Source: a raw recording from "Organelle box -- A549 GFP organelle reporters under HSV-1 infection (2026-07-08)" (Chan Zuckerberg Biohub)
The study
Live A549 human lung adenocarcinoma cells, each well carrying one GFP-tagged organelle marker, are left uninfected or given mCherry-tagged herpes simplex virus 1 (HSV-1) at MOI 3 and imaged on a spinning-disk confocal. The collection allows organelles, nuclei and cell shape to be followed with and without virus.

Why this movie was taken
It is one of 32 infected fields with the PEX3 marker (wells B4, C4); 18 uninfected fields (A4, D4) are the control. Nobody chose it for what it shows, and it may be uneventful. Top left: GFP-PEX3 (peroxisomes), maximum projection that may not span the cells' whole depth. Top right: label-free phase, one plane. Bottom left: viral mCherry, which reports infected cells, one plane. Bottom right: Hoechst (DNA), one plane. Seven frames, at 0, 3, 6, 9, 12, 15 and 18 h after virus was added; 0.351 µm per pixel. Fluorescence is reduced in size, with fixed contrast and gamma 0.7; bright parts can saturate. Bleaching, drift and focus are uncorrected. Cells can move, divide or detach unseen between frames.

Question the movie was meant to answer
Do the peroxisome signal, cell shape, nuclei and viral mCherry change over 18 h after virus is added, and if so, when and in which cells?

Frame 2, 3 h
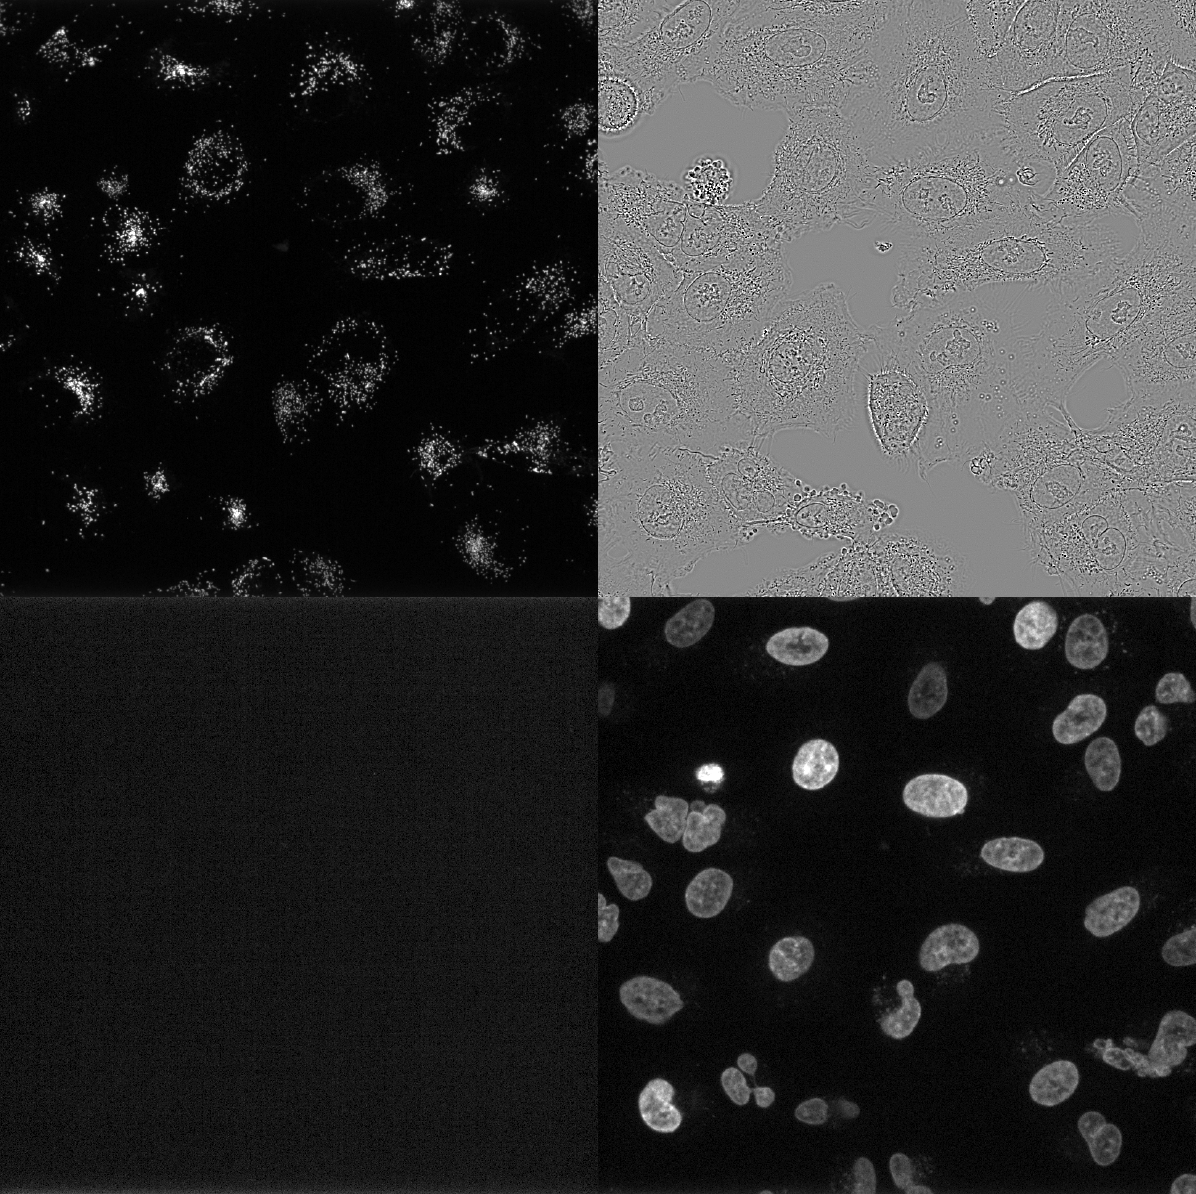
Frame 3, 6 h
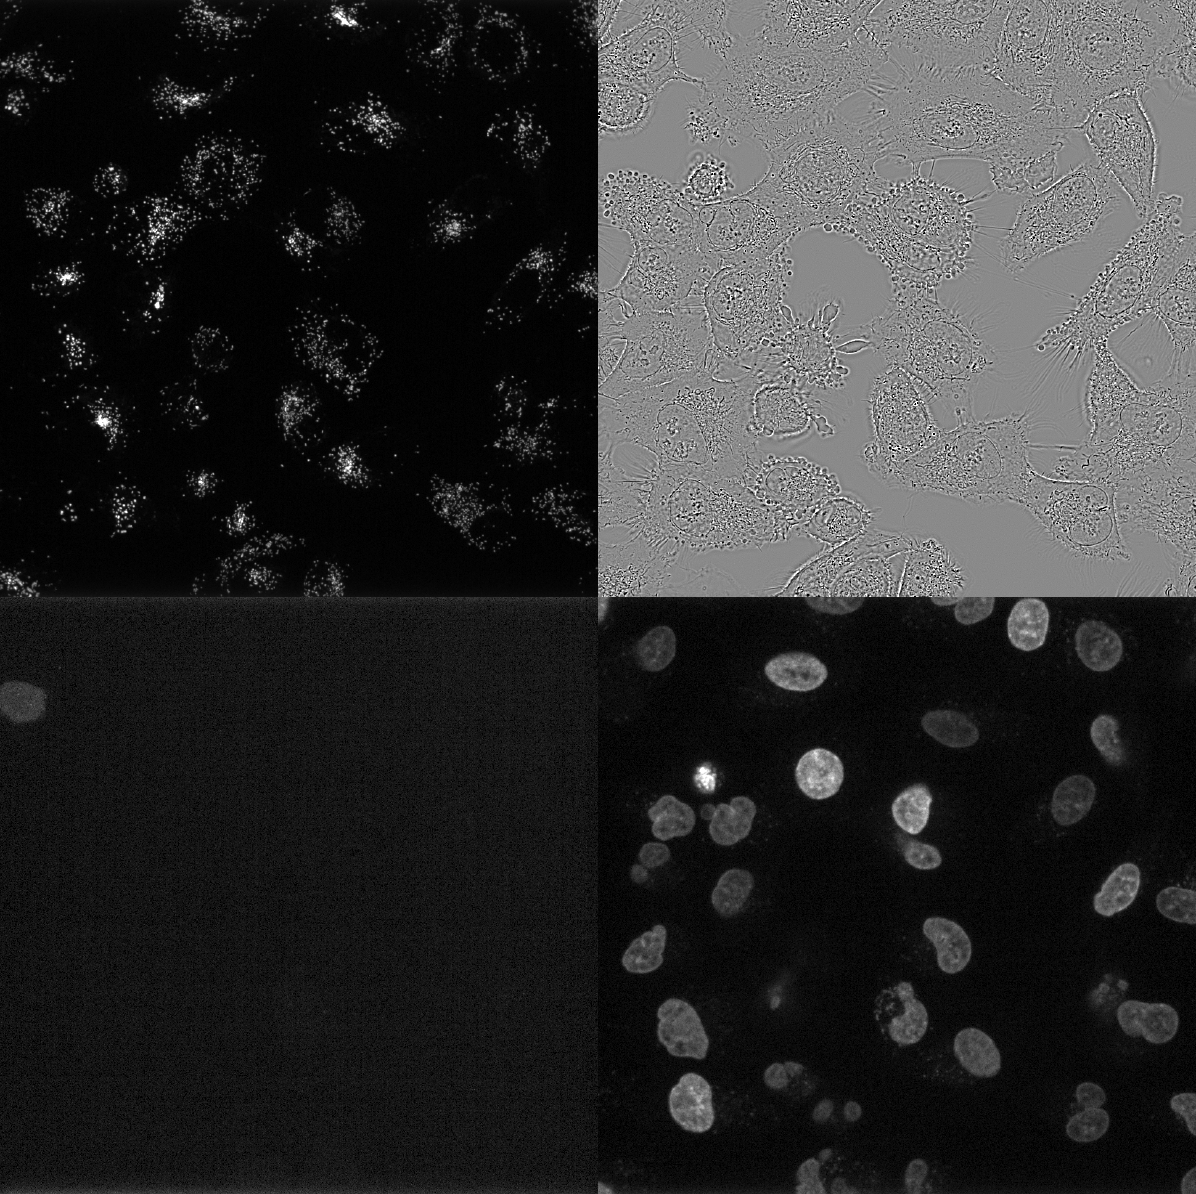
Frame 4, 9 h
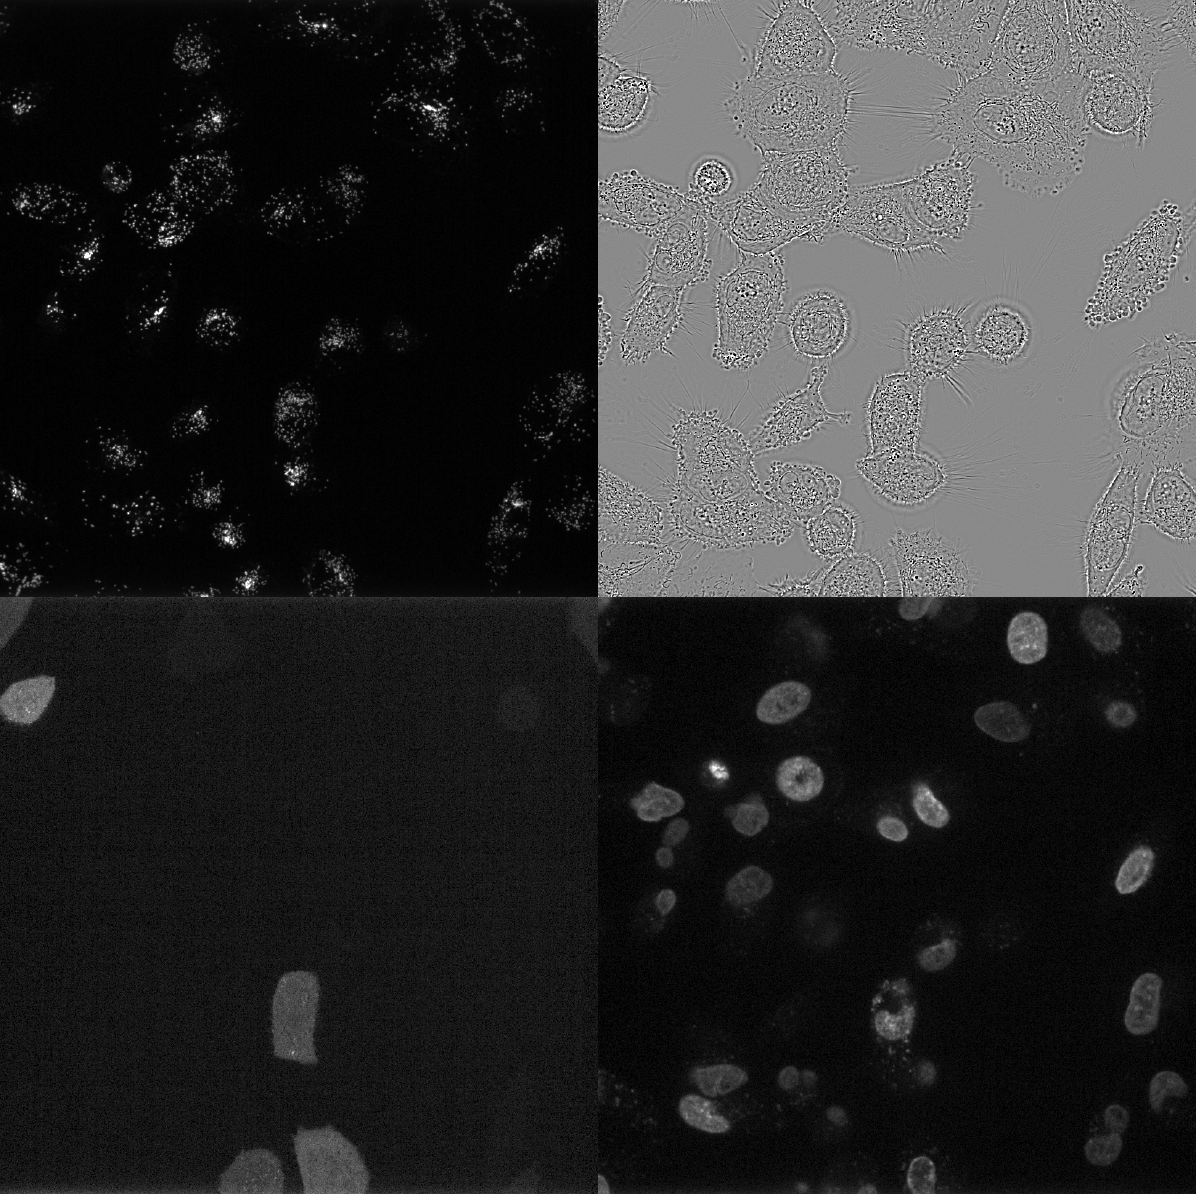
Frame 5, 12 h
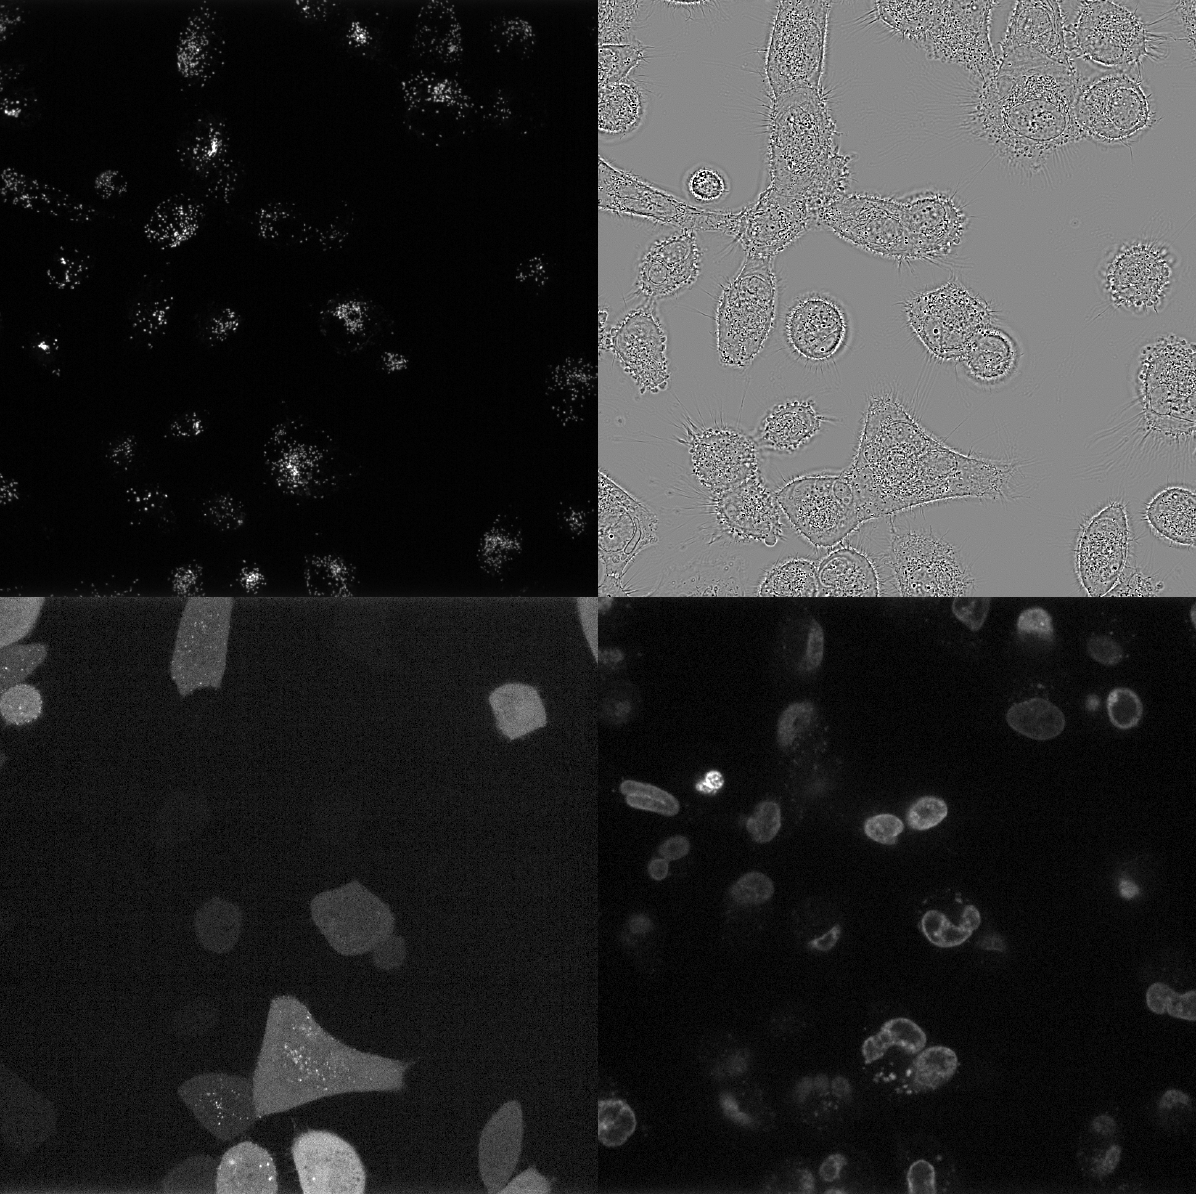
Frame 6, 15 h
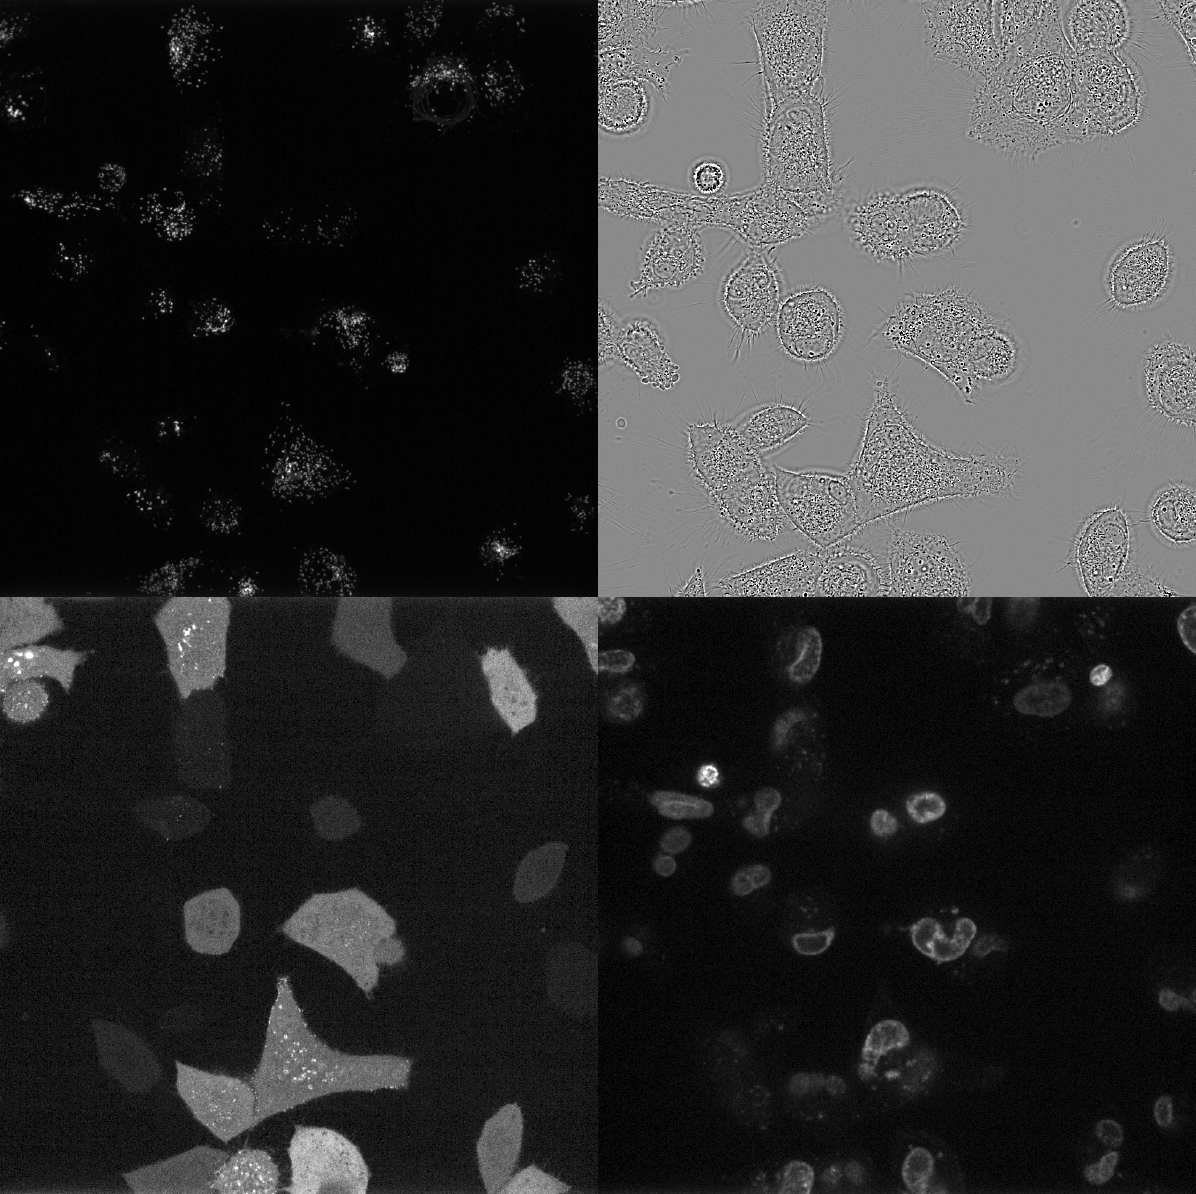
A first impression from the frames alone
Contraction comes before detectable viral reporter, then reverses while expression rises. Frames: cells narrow, bleb and leave retraction fibres by 6-9 h while most lack mCherry. Cell cover falls from 81% at 6 h to 63% at 9 h (earlier measurement). Several contracted cells later turn positive. The larger cell of the central pair then flattens into a fan and the budded-nucleus cell into a triangle while their mCherry climbs or persists. Uninfected fields stay spread or fill in. Knowledge: HSV-1 rounding is usually described as a late, progressive cytopathic effect, so an early phase that reverses during strong expression is less expected. Inference: there may be two states, an early actomyosin or adhesion response (entry signalling, immediate-early proteins or innate sensing) and a later re-adhesion programme. Reporter delay could make the contraction look earlier relative to infection than it is.

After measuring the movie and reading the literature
Infected cells shrink before viral glow appears
In one field of lung cancer cells given herpes virus, cells had pulled in by 9 hours while most still showed no viral reporter; later recovery was small, with one cell seen to re-spread and another apparent recovery better explained by two shrunken cells merging.

The tests this claim most needs cannot be run on this record: an immediate-early marker, mock medium without virions, dense time points and a membrane label. A per-nucleus test that could be run came out weak: strict contraction at 9 h in 6 of 95 reporter-negative nuclei over four infected movies, against 4 of 26 positive and 0 of 52 uninfected. It misses much rounding that the eye sees, but it does not support 'many' cells.

What is seen is this. In the main field A549 cells are spread to 3 h, some bleb at 6 h, and by 9 h they have pulled in, leaving retraction fibres. Cover falls from 0.83 to 0.62 between 6 and 9 h and to 0.49 at 15 h, with counted nuclei 26-32. Cover falls in 4 of 4 infected movies and 0 of 2 uninfected. In C4_2, however, counted nuclei also fall, so shrinkage and loss are not separated there.

At 9 h only 8.7% of main-field cell area is positive for mCherry, though about 60% of the cover loss has occurred. Three named contracted cells are at background. The lead over the reporter repeats in 2 of 3 other infected movies by area, and not in confluent B4_15. Of four strictly contracted negative nuclei in the main field, three could be linked and two turned positive. The simplest cause is infection with a delayed reporter, since rounding and blebbing are established (PMC7948757). That cause is inferred.

The reversal is smaller than claimed: cover regains 0.02-0.05 at 15-18 h. One of the two named examples holds. The fan goes from 890 to about 331, then 539, 803 and 711 µm². The triangle does not: two abutting cells at 9 h become one outline with two nuclei at 12 h, with no mCherry step between the nuclei as large as at true cell borders. Merging is likely; fusion is not proved.

Could the data form have made this? Phase and mCherry are single planes, so a rounding cell's section and overlapping cells can mislead area and fusion readings; 3 h gaps hide identities; gamma and fixed contrast limit faint mCherry. GFP projection was not used. None of these produces the visible gaps in infected movies only. Fields were offered as excerpts of 32, and two wells are few.

Nearest known work is PMC7948757. What is left as new is two single events, so interest is low. The record reports none of this, and searches of open papers returned no evident account of HSV-1 re-spreading.

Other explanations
1. Early signalling contraction, then a distinct re-adhesion programme (about 8%). For: background mCherry in three contracted cells; fan goes 890, 331, 539, 803, 711 µm². Against: cover unchanged at 3-6 h; field regain only 0.02-0.05; one followed example.
2. Bystander, paracrine or medium effect (about 10%). For: negative cells contracted; 1 of 3 linked in the main field never turned positive. Against: most area later positive. Mock medium without virions is not available, so untested.
3. Detachment or movement instead of shrinkage (minor in the main field; cannot be excluded in C4_2, where counted nuclei fall 48 to 32).
4. Triangle as overlap, or independent switching on (about 20%). For: single plane, 3 h gap; PMC5962101 found no salubrinal-induced fusion when the drug was given from 8-10 h, when cells were rounding. Against: one outline, two nuclei, no border-sized mCherry step between them.
5. Focus, display, projection: does not explain visible gaps in phase; see full report.

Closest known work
Nearest, PMC7948757 (passages opened): dual reporter HSV-1, HFF, MOI 3; rounding at late gC onset, then blebbing and thin protrusions. Same morphology and asynchrony. Differs: other cell type and staged reporter; no re-spreading in passages read.
PMC6249643 (passages opened): HSV-1-GFP in HeLa, MOI 10; CPE from 8-10 h. Shrink-recover volume cycles are for vaccinia; the abstract says not HSV.
PMC5671993 (passages opened): mCherry onset differs by more than 3 h between Vero cells; most onsets 100-300 min.
PMC5215335 (passages opened): pUL7-pUL51 stabilises focal adhesions and delays rounding.
PMC5962101 (passages opened): HSV-1 syncytia by mutation or salubrinal.
Left as new: one fan cell re-spreading as expression rises, and one pair apparently merging after contraction; both are single events.

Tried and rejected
A check: low per-nucleus mCherry threshold called uninfected nuclei positive and crashed; replaced by checks. Even then the percentile reference checks of 32 uninfected D4_3 nuclei positive at 9 h. Tracked mCherry areas: median ratios 12-15 h 1.06-1.18; 15-18 h 1.22, 0.93, 1.17, 1.05; biased by merging, splitting and brightness, and B4_15 is below 1. A check: phase component area joined touching cells at 9 h. Tests not possible here: immediate-early timing, mock medium, inhibitors, dense tracking, membrane label for fusion.

